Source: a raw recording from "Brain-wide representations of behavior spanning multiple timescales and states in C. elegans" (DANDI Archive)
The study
The authors record calcium in neurons across the head of freely crawling adult C. elegans, with locomotion and feeding measured at the same time by a separate camera. They ask how neurons represent behaviour, over which timescales, and how this depends on the animal's state. Some animals received one brief heat pulse; others were recorded without a stimulus.

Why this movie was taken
It is one animal of the heat-pulse group, a young adult of NeuroPAL strain SWF702. The clip is 100 volumes (775-874 of 1615), one every 0.6 s, from 0 to 59.55 s. An infrared laser warms the worm by about 10 C for 1 s at about 16 s; the warming is gone within 3 s. A stage tracks the head under a spinning-disk confocal microscope. Spots are neuronal nuclei, not identified here. Left: GCaMP as recorded (brighter when calcium rises), turning with the head. Top right: GCaMP centred and rotated to hold the head roughly still. Bottom right: calcium-insensitive red nuclear markers, aligned alike; changes shared with this panel are motion or focus. Maximum projection over depth, lightly smoothed, so nuclei overlap; fast movement smears them. Alignment is rigid; bleaching is uncorrected. Contrast is fixed. Pixels 0.36 µm. The picture may be rotated or mirrored. The clip was not chosen for its content.

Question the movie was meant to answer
Does GCaMP brightness in head nuclei change over the minute, in which nuclei and when, and is any change related to the heat pulse or to movement?

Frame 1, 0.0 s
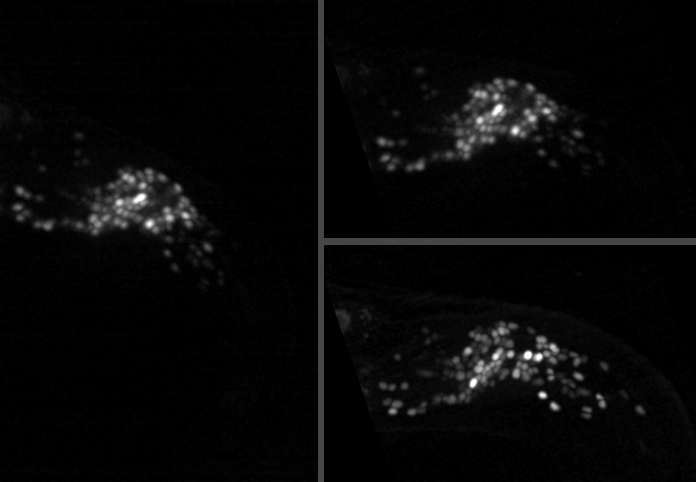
The filmed system is most of a worm's brain: neurons of the head ganglia, packed around the pharynx and the nerve ring, where their processes synapse. Only nuclei are labelled, so the neuropil stays dark. The dense cluster is the main ganglia; sparser nuclei ahead of it reach toward the nose, and a chain trailing backward along one edge is probably the retrovesicular ganglion and start of the ventral cord, which would make that side ventral. Sensory neurons feed interneurons that select forward crawling, reversal or turning, and motor neurons bend the head. Calcium entering during depolarisation also rises in the nucleus, over seconds, where GCaMP reports it.

In other work, AFD and other thermosensory neurons respond to warming, and abrupt heating often triggers reversal. The pulse at about 16 s tests whether such input alters activity across the circuit briefly or for longer.

The animal is now unstimulated, its head curved with the anterior nuclei swung to one side. GCaMP is uneven: a few nuclei in the main ganglia are very bright, while several anterior nuclei strong in the red markers are dim. Because expression and resting calcium differ between neurons, one frame cannot show which are active; only changes from this baseline can.

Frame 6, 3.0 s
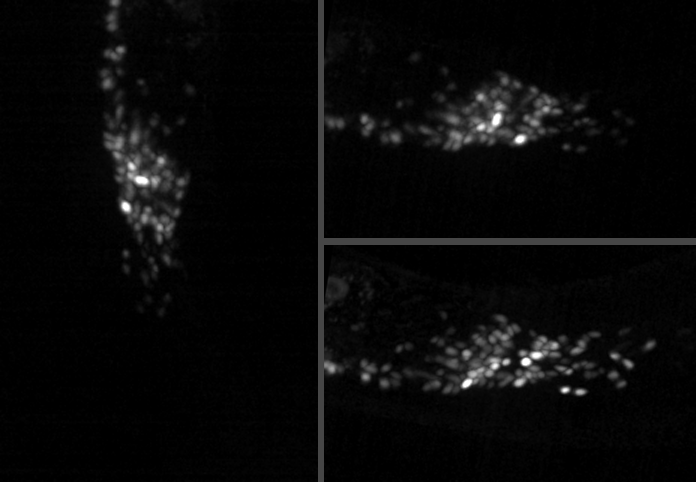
The worm is crawling backward, with a bend arriving from the body and passing into the head. The recorded velocity over these 3 s averages about -0.06 mm/s. At first the nose pointed toward the side of the chain, the presumed ventral side. The ganglia and chain then swing ventrally by roughly 60 degrees while the nose turns much less, as expected when the tail leads and the neck changes line before the nose does. The head is now nearly straight and starting to curve slightly the other way. Alternating contraction of dorsal and ventral muscle produces such bends; in backward crawling the wave runs toward the nose.

Calcium shows no circuit-wide change. The bright central nuclei stay bright through the swing. A nucleus at the ventral edge of the main ganglia brightens from about 1.2 s and remains bright. This may be a calcium rise during the reversal, but the red marker at the same place brightens by a similar proportion, so changing overlap or focus could explain it. The pulse is still to come, so this reversal and any activity with it are spontaneous.

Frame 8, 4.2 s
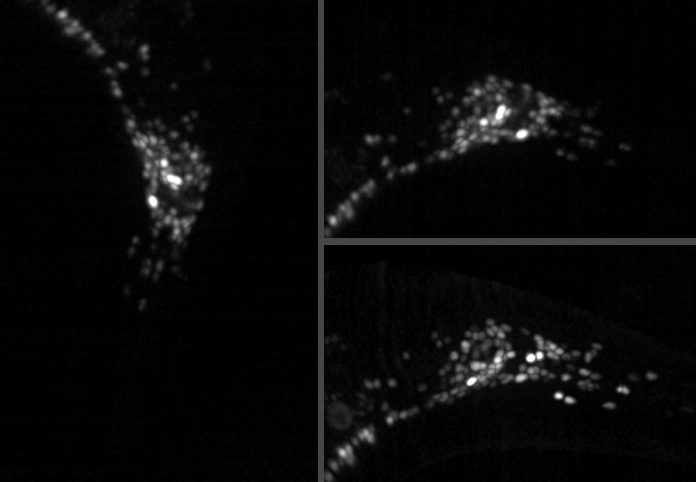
The worm is still backing up, and a new bend toward the chain, presumably ventral, enters from the neck within 1.2 s. Recorded velocity remains about -0.06 mm/s. Most of the motion is in the neck: the chain swings by tens of degrees relative to the ganglia, while the nose turns less and toward the same side. A neck that bends before the head fits a backward wave, in which each body segment takes up a curve before the segment nearer the nose does.

No calcium rise spreads through the ganglia. The ventral-edge nucleus stays very bright while the red marker near it dims slightly, making focus or overlap a weaker explanation. Its calcium is probably high, but not visibly tied to bend direction, since it is bright both when straight and when bent. Chain nuclei brighten in the red markers too, so that is not evidence of calcium.

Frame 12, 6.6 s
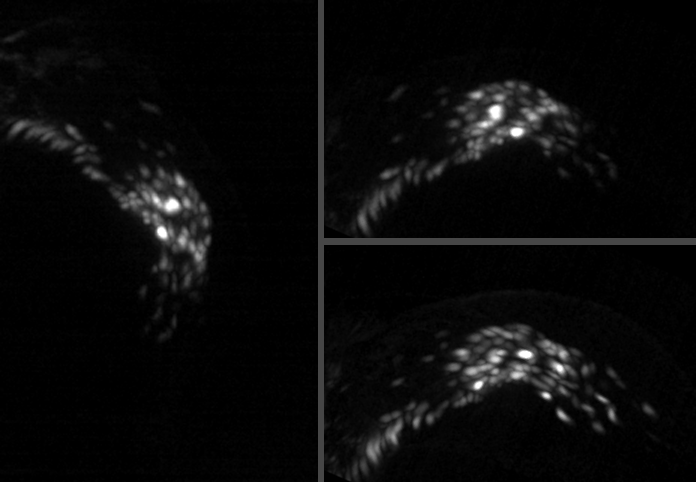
The worm reaches the end of its spontaneous reversal as the ventral-side bend deepens and moves forward through the head. At 4.2 s much of the curvature lay in the neck. By 5.4 s the chain and the rear of the ganglia have straightened into line, and the sharpest bend sits within the main ganglia, as expected of a bend passing toward the nose during backing. The recorded reversal stops at about 6.0 s. Immediately afterwards the worm moves fast enough for nuclei to streak in both channels, and the bend includes the anterior nuclei, so the streaking marks the switch out of backing.

In other work, reversal involves command interneurons such as AVA. Here no nucleus clearly switches on as the reversal ends: the ventral-edge nucleus and bright central group remain at or near the top of the display range, where a further rise would be hidden. The central nuclei merge, and fainter nuclei look stronger at the end, but the red markers show similar blurring and brightening, pointing to motion. All this precedes the heat pulse, so the reversal is spontaneous.

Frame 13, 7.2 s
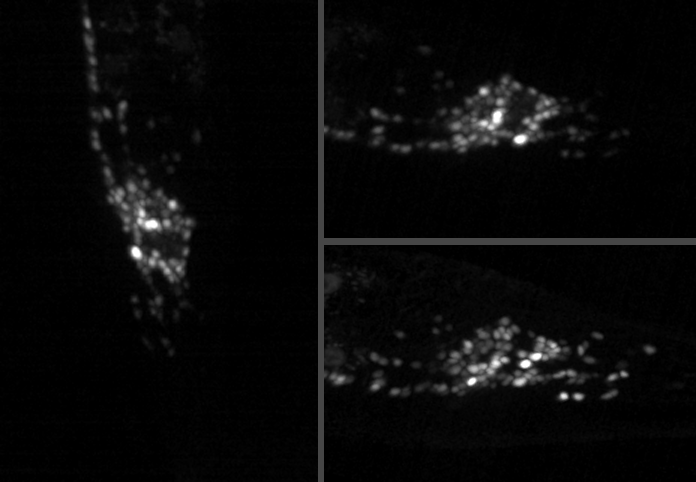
The worm snaps out of its deep ventral bend and is almost straight within 0.6 s, having just switched from backing to forward crawling. Recorded velocity for this period is forward, about 0.09 mm/s. The neck does most of the turning: the chain swings by several tens of degrees into line with the nose, which turns much less. Releasing the bend probably involves ventral muscle relaxing while dorsal muscle contracts, setting the head up to lead.

The nucleus-poor gap within the ganglia, probably the nerve ring neuropil, is clear again now that the streaking has ended; it was also visible during the bend at 6.0 s. The ventral-edge nucleus and central group stay bright just after the reversal, so their calcium does not visibly follow curvature, and any fall with the change of direction has not yet appeared. Fainter nuclei that seemed stronger at 6.6 s lose that prominence, supporting motion rather than activity. A nucleus on the dorsal side of the rear ganglia is distinctly bright after the switch. No wider set of nuclei switches on.

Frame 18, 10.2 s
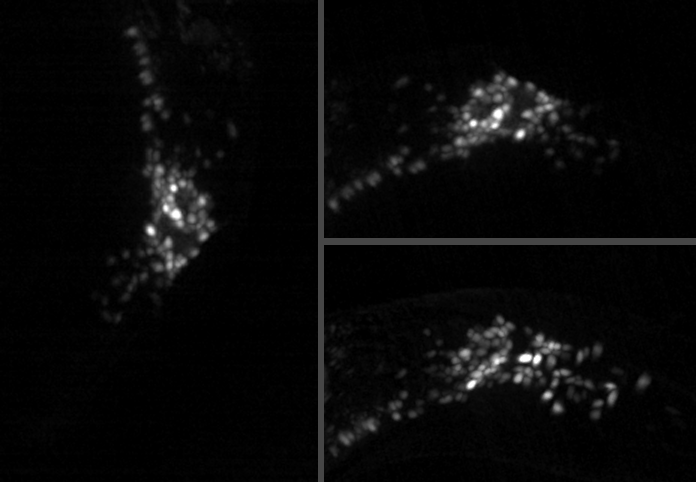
The worm crawls forward while building another bend toward the presumed ventral side. Recorded velocity is forward, about 0.06-0.09 mm/s, so this bend is steering during forward movement even though the neck moves first. From 7.8 to 8.4 s the chain swings away from the nose's line while the nose barely turns. The bend is then largely held until 9.6 s; by 10.2 s the nose has swung ventrally, so the curvature includes the anterior ganglia. Neck-first motion within a second or two is therefore not by itself proof of backing.

Calcium again shows no circuit-wide change, but individual nuclei begin to diverge now that the worm goes forward. The ventral-edge nucleus fades modestly from about 9.0 s, to roughly four-fifths of its level at 6.6 s, even as the bend deepens. Behind the central pair, another nucleus brightens from about 9.0 s and stands out by 10.2 s while the red signal there stays low, so a calcium rise is more likely than changed overlap. The dorsal nucleus that was bright at 7.2 s declines slowly. The pulse is still about 6 s away, so this is all spontaneous.

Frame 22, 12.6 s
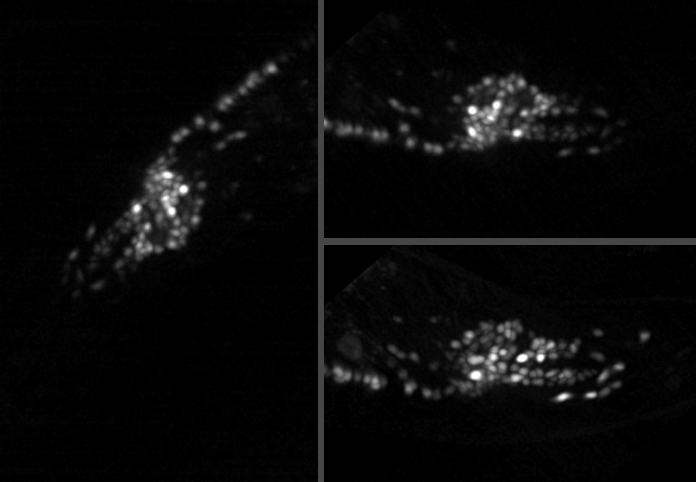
The worm keeps crawling forward, releasing its ventral bend, making another quick ventral head swing, then nearly straightening, all before the heat pulse. Recorded velocity stays forward at about 0.06-0.07 mm/s. The bend eases by 10.8 s; the head streaks at 11.4 s and is clearly bent again at 12.0 s. By 12.6 s the neck has swung past straight, toward slight dorsal curvature. Over the interval the chain turns much more than the nose and ends close to its line, as expected when the neck follows the head's path.

The nucleus just behind the central pair stays bright through both postures and stands out at 12.6 s, without a matching rise in the red markers, so a spontaneous calcium rise is likely. A nucleus on the dorsal edge of the ganglia has also brightened gradually during this forward run, with flat red signal. A more ventral nucleus brightens at the end, but over a bright red-marked nucleus, so focus or overlap may contribute. The ventral-edge nucleus remains among the brightest but fluctuates and stays below its level at the end of the reversal, while the nearby red marker has not fallen in step. Its calcium is probably declining during forward crawling.

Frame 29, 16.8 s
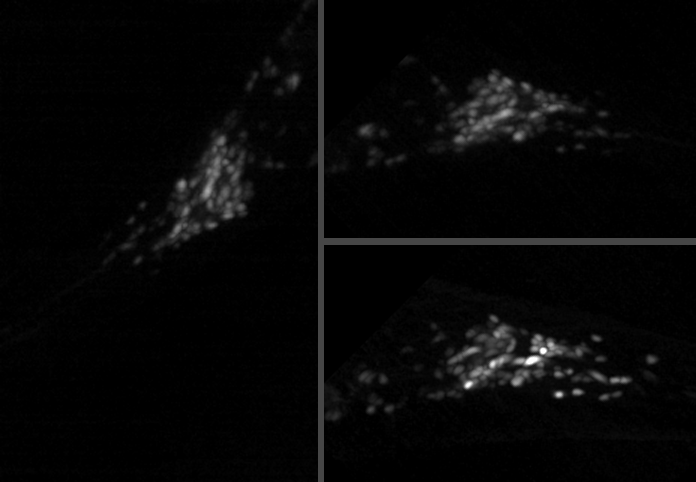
The worm reacts abruptly around the time of the heat pulse, probably with a heat-evoked escape. Beforehand it was crawling forward at about 0.07 mm/s, made one more ventral bend (13.2-13.8 s), relaxed, and was nearly straight and quiet by 15.6 s. At 16.2 s the head swings ventrally fast enough to smear nuclei into arcs in both channels. By 16.8 s the smears run mostly along the body axis and the ganglia have shifted tailward in the tracked field, just as the recorded reversal begins. Thermosensory input to the reversal command neurons could do this so quickly. Coincidence remains possible in one animal, but two other heated worms from this dataset also began reversing at 16.8-16.9 s, so heat is the likelier cause.

Before the pulse, the nucleus behind the central pair and the dorsal-edge nucleus stayed bright until 15.6 s, while the ventral-edge nucleus had declined by about a third since the earlier reversal. GCaMP then dims across the whole head by about a quarter relative to the red markers. Smearing spreads light without removing that much of it, and the same dip occurs in other heated worms but not in three unheated ones. Warming lowering GCaMP fluorescence fits best, so this is not evidence of circuit-wide calcium falling. No nucleus clearly switches on; a calcium response may be hidden by motion and dimming.

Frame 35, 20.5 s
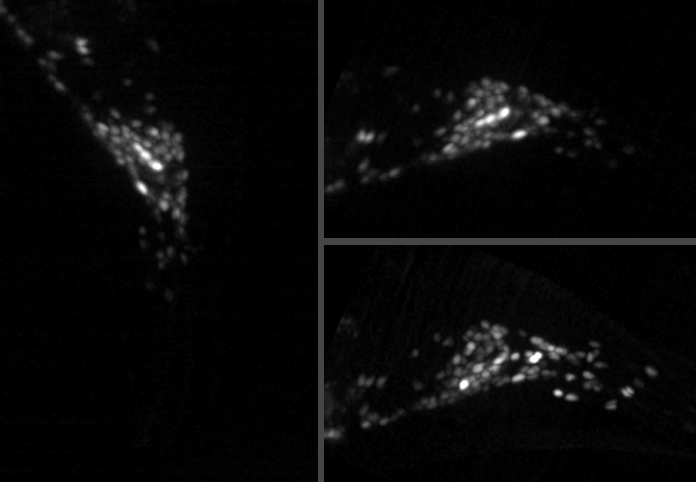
The worm settles into sustained backing, and its main bright neurons brighten as it does. Recorded velocity is about -0.09 to -0.10 mm/s. Smearing has ended by 17.4 s, and the head stays nearly straight until 18.6 s. The chain then swings ventrally from 19.2 s, with the nose turning less, leaving a ventral bend centred on the ganglia by 20.5 s. This neck-first order fits a body bend arriving from behind.

At 17.4 s the nuclei are sharp, but the central group and ventral-edge nucleus are still muted. They are no dimmer, in proportion, than the ganglia as a whole, so the remaining effect of warming can account for this and a calcium fall at the pulse need not be assumed. From 17.4 to 20.5 s the ventral-edge nucleus brightens by nearly half and the foremost central one by about a third, roughly two to three times the recovery of the ganglia as a whole, without a matching rise in the red markers. Calcium in these neurons is therefore probably climbing during the reversal. In contrast, the dorsal-edge nucleus that had brightened during the preceding forward run stays at about half its earlier level after cooling, so its calcium has probably fallen with the switch to backing.

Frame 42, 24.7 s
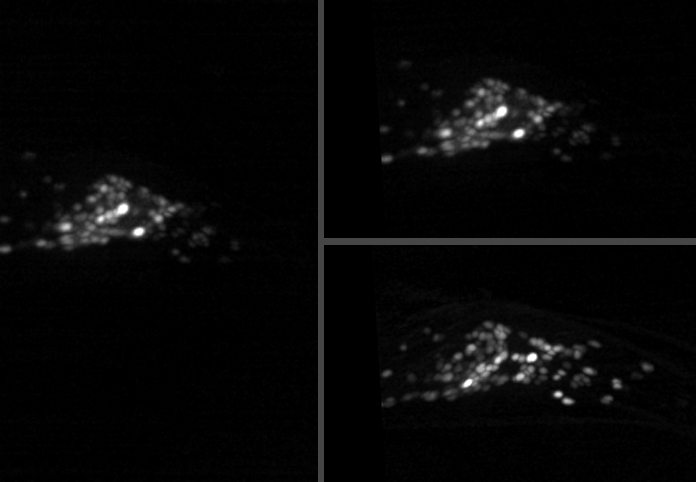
The worm is probably still backing up, and two successive changes of heading support this better than any earlier movement. By 21.7 s the neck has turned in line with a new direction, and by 22.9 s the ganglia and nose have followed. At 23.5 s the neck swings again, the ganglia turn by 24.1 s and the nose by 24.7 s, so the head rotates dorsally by roughly 70 degrees. Each bend thus travels toward the nose, as when the tail leads, although tracking still hides travel.

Warming is over, so temperature no longer explains GCaMP differences. The foremost central nucleus and the ventral-edge nucleus become more prominent by 24.7 s, while nuclei behind them in the central row fade from their 20.5 s level. The red markers do not change likewise, so calcium has probably diverged within this group, although altered overlap may contribute. A nucleus at the rear of the ganglia also stands out at the end, too briefly to call active. No circuit-wide activation follows the pulse.

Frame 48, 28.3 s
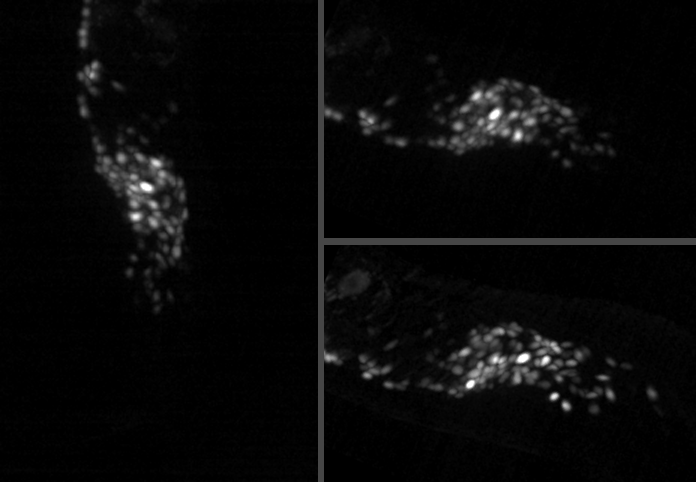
The worm continues backing up to about 28.3 s, when the recorded reversal ends, as another bend, this time dorsal, passes from neck to nose. By 25.9-26.5 s the neck has curved dorsally, with the chain on the outside of the bend, while the ganglia and nose have turned much less. They then swing ventrally by roughly 60 degrees into line with the neck by 27.7-28.3 s, reversing the previous dorsal turn. In forward crawling the head should lead, so this alternation is a backward body wave; the whole heat-associated reversal has lasted about 11 s.

Calcium still diverges within the bright group. The foremost central nucleus stays bright through the whole swing, whereas the ventral-edge nucleus dims after about 26-27 s, though the red marker near it dims too by 28.3 s, so a calcium fall is not yet certain. A nucleus on the dorsal side of the rear ganglia brightens steadily, by roughly half between 24.7 and 28.3 s, with no change in the red signal there, so its calcium is probably rising toward the end of the reversal. The rear nucleus noted at 24.7 s persists to about 27.7 s, then fades, so it was not a one-frame flicker.

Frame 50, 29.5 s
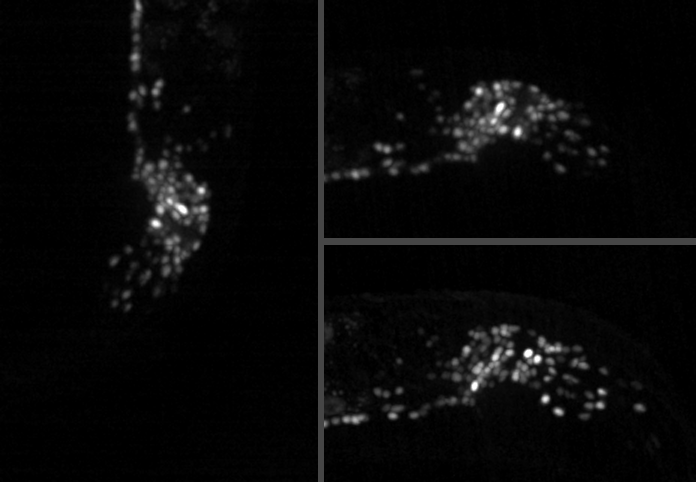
The worm has stopped reversing and now bends its head actively toward the presumed ventral side, with the nose leading. The recorded reversal ended at 28.3 s and slow forward movement follows. The chain keeps almost the same heading from 28.3 to 29.5 s, while the anterior nuclei swing ventrally by roughly 30-40 degrees, past the neck's line. A bend simply passing forward in a reversal would bring the nose toward that line, so this is a new ventral bend made at the change of direction. In other work, neurons including RIV, SMB and SAA are associated with turns, which occur at the transition from backward to forward movement but not during sustained backing [PMC10617738]; none is identified here.

The ventral-edge nucleus recovers only part of its brightness, to about four-fifths of its level late in the reversal. The nearby red marker is also lower than it was, so focus or overlap may contribute. The foremost central nucleus stays bright and the dorsal nucleus persists. A nucleus just behind the central one begins to brighten as the turn starts, with flat red signal. A smaller nucleus farther forward on the dorsal edge, dim throughout the reversal, starts to rise.

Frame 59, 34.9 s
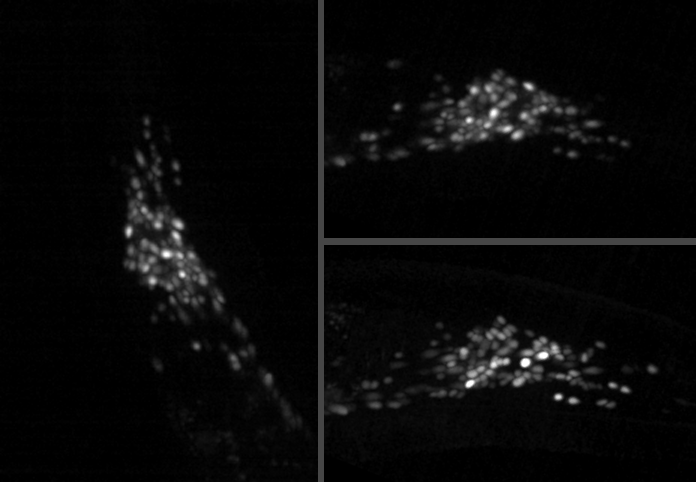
The worm completes a large ventral turn while crawling forward, the usual way a reversal ends in a new heading. Recorded velocity is forward, rising from about 0.04 to 0.06 mm/s. The nose stays bent ventrally while the neck rotates after it in the same direction. By 34.9 s both have turned by roughly 150 degrees, fastest between 32.5 and 33.7 s, and the bend has eased. A body following its nose around such a curve fits an omega-like turn. In other work, worms heated at the head typically reverse, make an omega turn and then move off in a new direction [PMC5189946]; here that order is seen after the pulse, so heat is a plausible but unproven cause.

The foremost central and ventral-edge nuclei weaken as the turn proceeds, the ventral-edge one by about a third, while the strongest red markers persist. Their calcium is probably falling, although rearranged overlap may contribute. The forward dorsal nucleus does the opposite: it climbs steadily through the whole turn, to more than double its level at 29.5 s, while the red signal there stays flat. This is the clearest calcium rise of the interval, and it accompanies forward movement rather than appearing only when the turn ends. No circuit-wide activation accompanies the turn.

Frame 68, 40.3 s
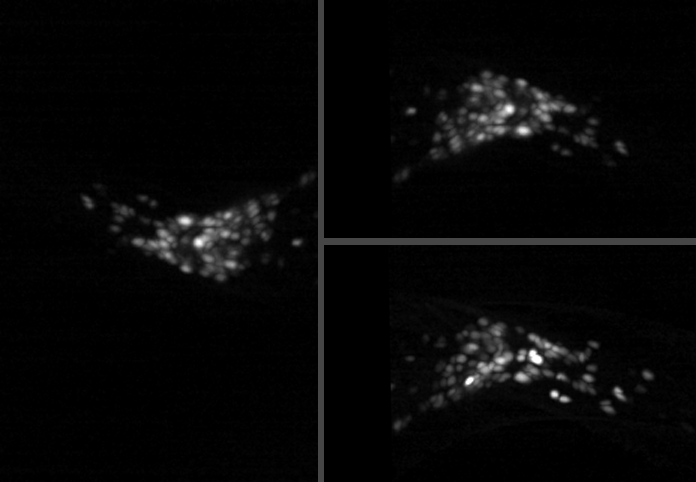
The worm holds its new posture after the turn, then reverses again. Its head is nearly stationary from 34.9 to 37.3 s, when the recorded reversal begins. The far end of the neck starts swinging toward the ventral side by 38.5 s, then moves much faster. By 40.3 s the whole head has rotated by roughly 70 degrees, undoing part of the previous turn and leaving a deeper ventral bend. Motion that retraces the curve is what backing along the same path produces. At about 21 s after the pulse, direct heating cannot be the trigger; a lingering effect of heat and spontaneous switching both remain possible.

The ventral-edge nucleus, subdued during the quiet phase, brightens clearly by 39.7-40.3 s, and the foremost central nucleus strengthens slightly. Their calcium probably rises with the reversal, but nearby red-marked nuclei also brighten or merge in the bend, so overlap contributes. The forward dorsal nucleus stays bright while the head is still, then declines gradually, to about two-thirds of its peak by 40.3 s, with unchanged red signal. Its activity was therefore not a brief flicker: it outlasts the turn and falls as backing takes over. Most other nuclei change little.

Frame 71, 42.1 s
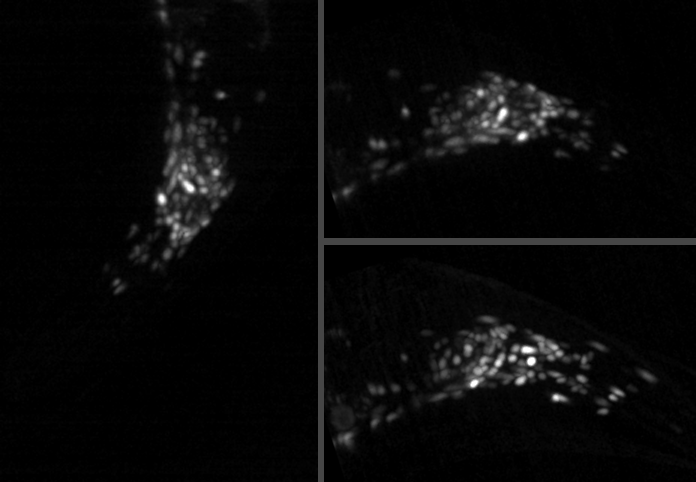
The worm continues what is probably its second reversal, and the evidence for backing up is now stronger. The neck swings further ventrally, most clearly by 40.9 s, and the nose then turns toward the neck's line. By 42.1 s the neck has rotated by roughly 60 degrees and the nose by rather more, so the deep ventral bend eases. Together with the rotation before 40.3 s, this undoes most of the roughly 140-degree turn, as expected if the worm retraces its curved path. The ganglia also drift tailward in the tracked field, and by 42.1 s many nuclei streak along the body axis in both channels, which fits fast backward travel.

The foremost central and ventral-edge nuclei stay very bright while the bend opens, without a matching rise in the red markers. Bend-related overlap therefore explains their brightness less well, and sustained calcium during this movement is more likely, although both were also bright in other postures. The central spot lengthens, possibly as a neighbour separates from it in projection. No wider activation appears.

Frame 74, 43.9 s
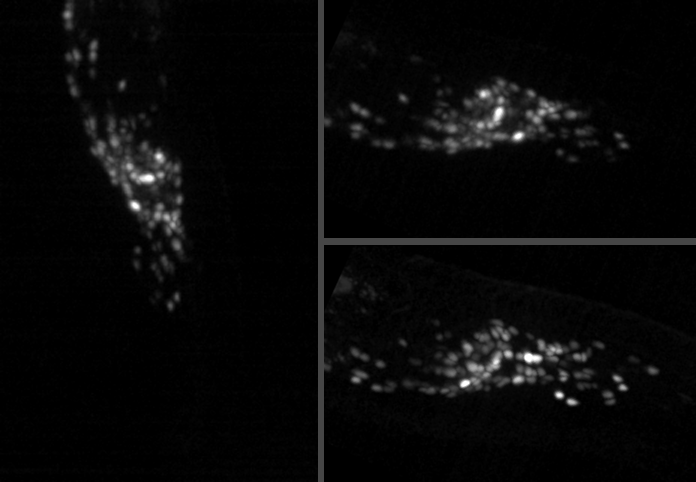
The worm is probably still reversing as the deep ventral bend leaves through the nose and a new, opposite bend begins to enter from the neck. Neck and nose both rotate dorsally by about 20 degrees by 42.7 s. The nose then keeps turning, to nearly 50 degrees in total, while the front of the neck holds its line. By 43.9 s the chain farther back has started curving dorsally. Bends of alternating direction arriving tail-first fit a backward body wave, though tracking hides travel. Streaking is gone, so head motion has slowed.

The foremost central and ventral-edge nuclei stay bright as the head straightens, further weakening bend-related overlap as the cause. A nucleus on the dorsal side of the ganglia, just behind the central one, brightens from 42.1 to 43.9 s without a matching red-marker rise. This is probably a local calcium rise, but less smearing and altered overlap may contribute. Most other nuclei change little, so this movement again recruits no visible circuit-wide activation.

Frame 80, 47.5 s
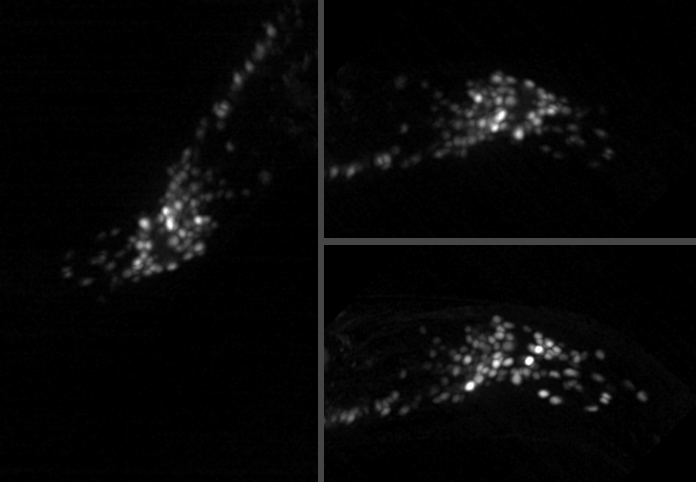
The worm ends its second reversal at about 46.3 s and begins another ventral turn. Until then the dorsal bend moves forward along the neck, with the chain on its outside, while the nose begins to turn ventrally toward the line of the rear neck. The nose then swings faster, by roughly 50 degrees by 47.5 s, as the neck straightens and recorded movement becomes forward. Now the nose points well ventral of the neck's line, so a dorsal bend leaving through the head cannot explain this posture; ventral head muscles are probably contracting. This repeats the sequence seen near 29 s, though no turn motor neuron is identified.

The ventral-edge nucleus stays very bright until about 46 s, then fades clearly by 47.5 s. The red marker near it dims at the same moment, so part of this drop may be focus or overlap. Just behind the foremost central nucleus, a second nucleus that was dim but already separate at 43.9 s brightens by more than half by 46.3 s, with no rise in the red signal, and stays bright into the turn. Its calcium probably rises at the switch from backing to turning, as it did more weakly near 29-30 s. The dorsal nucleus from 43.9 s remains prominent. No circuit-wide activation accompanies the switch.

